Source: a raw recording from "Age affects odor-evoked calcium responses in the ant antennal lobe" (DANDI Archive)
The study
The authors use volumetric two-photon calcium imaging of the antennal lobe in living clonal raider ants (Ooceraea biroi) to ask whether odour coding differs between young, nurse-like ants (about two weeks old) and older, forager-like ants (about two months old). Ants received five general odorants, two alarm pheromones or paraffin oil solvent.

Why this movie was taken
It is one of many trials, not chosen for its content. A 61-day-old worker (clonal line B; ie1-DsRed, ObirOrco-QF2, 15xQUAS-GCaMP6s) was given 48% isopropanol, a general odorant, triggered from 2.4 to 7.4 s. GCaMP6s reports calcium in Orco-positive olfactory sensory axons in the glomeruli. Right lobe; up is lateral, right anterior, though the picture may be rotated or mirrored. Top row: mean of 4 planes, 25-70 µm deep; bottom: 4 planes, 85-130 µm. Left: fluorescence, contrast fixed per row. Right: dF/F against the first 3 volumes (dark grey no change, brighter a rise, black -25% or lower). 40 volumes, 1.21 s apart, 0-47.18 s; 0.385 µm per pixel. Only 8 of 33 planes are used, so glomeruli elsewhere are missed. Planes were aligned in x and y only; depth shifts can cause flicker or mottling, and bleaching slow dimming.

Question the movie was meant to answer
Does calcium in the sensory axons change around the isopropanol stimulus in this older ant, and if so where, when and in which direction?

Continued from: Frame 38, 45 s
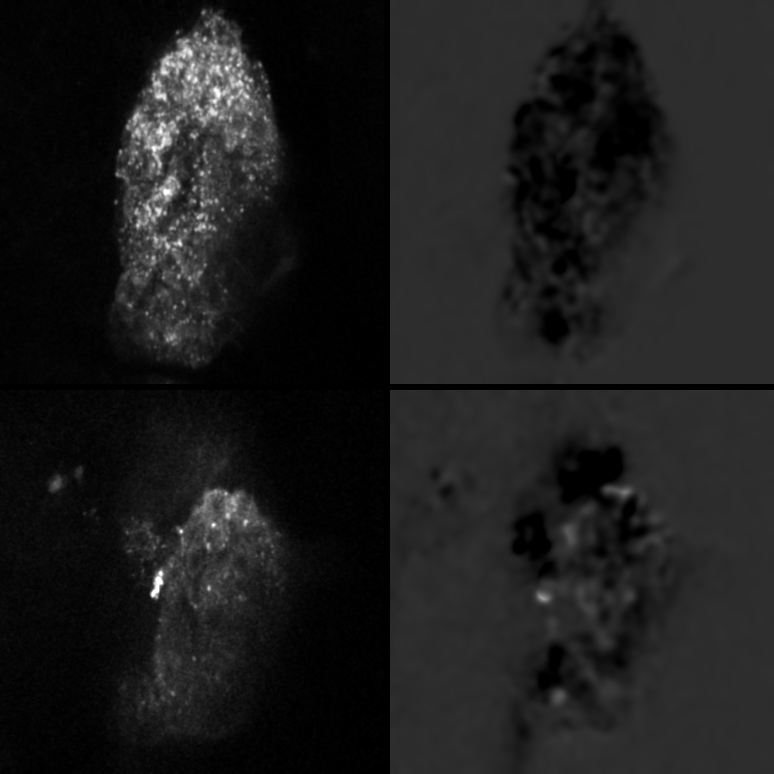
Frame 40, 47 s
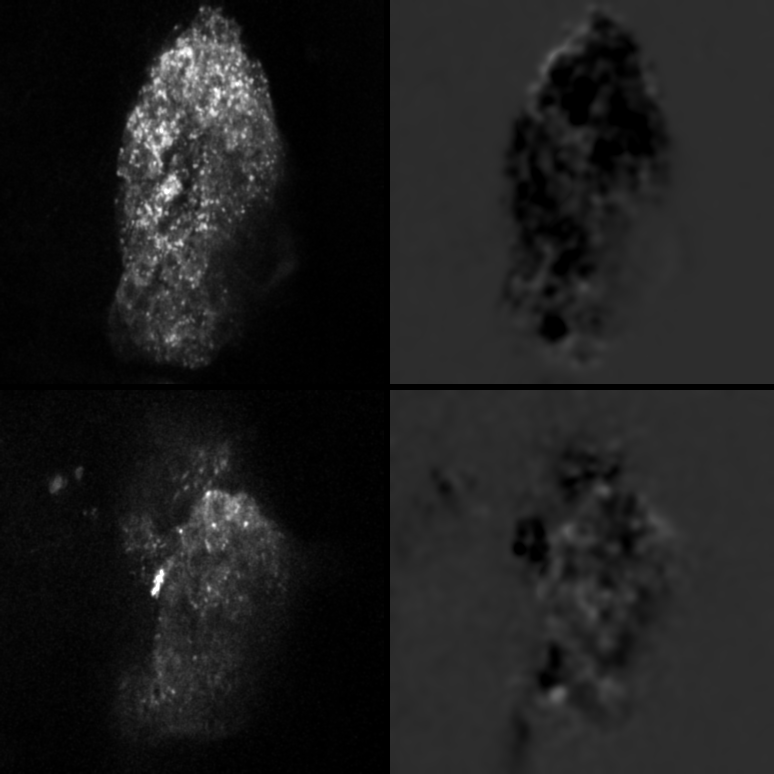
The antennal lobe probably begins settling back toward its earlier depth, and its sensory axons end the recording, about 40 s after the isopropanol pulse, with no new calcium response. The puncta beyond the deep lobe's lateral tip re-form out of the haze at 46 s and sharpen slightly at 47 s, still about 10% below baseline, while the bright rim beside them fades. The compact rise at the intense posterior spot vanishes within one volume, faster than GCaMP6s usually decays, so it was most likely a shift. Realignment is incomplete: the neighbouring posterior puncta and most shallow terminals stay dark, with some bleaching probable.

A thin rise now follows the shallow lobe's lateral-posterior margin. This edge has flickered above and below baseline since before the odour could act, and the terminals that responded to isopropanol, farther in, are themselves below baseline. The rim is therefore probably movement and does not count against the early response. This trial shows one local excitation by isopropanol and no secure inhibition; a small or unsampled glomerular response could have been missed.

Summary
Odorant receptors paired with Orco depolarise antennal neurons, and calcium entering their axon terminals in the antennal lobe drives transmitter release; GCaMP6s reports that calcium. The shallow terminals glowed at rest at 0 s. From 5 s, about 2.4 s after the isopropanol trigger, calcium rose in lateral-posterior shallow terminals, reaching about 40% above baseline at 8 s, just after the pulse ended. It fell to about 20% at 13 s, was cut briefly by movement at 15 s, stood at about 11% at 19 s and was near baseline by 24 s.

The lobe meanwhile probably moved repeatedly in depth, notably at about 4, 15, 24, 28-30 and 39 s. Labelled puncta beyond the deep lobe's lateral tip were dim and blurred at 19 s, bright and sharp from 24 to 34 s, sank about 40% below baseline by 42 s and had partly re-formed by 47 s. The shallow terminals progressively darkened by almost a fifth, probably through bleaching plus displacement, though a fall in resting calcium is possible.

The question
Yes, calcium very probably changes, as a local rise. One lateral-posterior group of shallow sensory terminals, with a weaker extension anterior to the core, rises during the pulse, peaks at 8 s and decays over about 15 s. Movement does not account for it: the lobe moved more at 4 s and at 24-31 s without raising this patch, and changes elsewhere in the lobe do not predict it. The same terminals brightened from the same volume in another isopropanol trial on this ant, though less, and stayed flat with ethylpyrazine; another older ant given isopropanol rose at a matching place with the same timing. A third ant's trial was too unsteady to settle it. No secure decrease followed isopropanol. I saw no lobe-wide excitation, but this ant's other isopropanol trial also excited medial and deep terminals strongly, which barely rose here, so the response varies between trials. No solvent trial was compared, unsampled glomeruli could be missed, and these ants say nothing about age.

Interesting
1. The deep lobe's posterior puncta dip by about 10% between 7 and 11 s, keep their fine pattern, and recover at 13 s. They dip at the same time in this ant's other isopropanol trial but not with ethylpyrazine. This could be a brief fall in calcium, perhaps from presynaptic inhibition, or a small movement that the odour provokes; their deeper late decline probably has another cause. Confidence in calcium is low. Repeated odour and paraffin oil trials, with a calcium-insensitive label in the same axons, would separate these.

2. The brain appears to move in recurring, uneven steps, with shallow and deep tissue sometimes out of phase. Gut or muscle contractions could cause this. I am fairly sure of movement, unsure of its source. Faster volumes, three-dimensional registration and simultaneous filming of the body would test it.

3. The 8 s patch left a compact, ring-like posterior spot about 15 µm across, as one glomerulus with sensory terminals in its outer shell might, while the terminals anterior to it recovered sooner. Confidence that it responds to isopropanol is high; that it is a single glomerulus, low to moderate. All 33 planes, several isopropanol doses and repeats should show how many glomeruli respond, and how reliably.

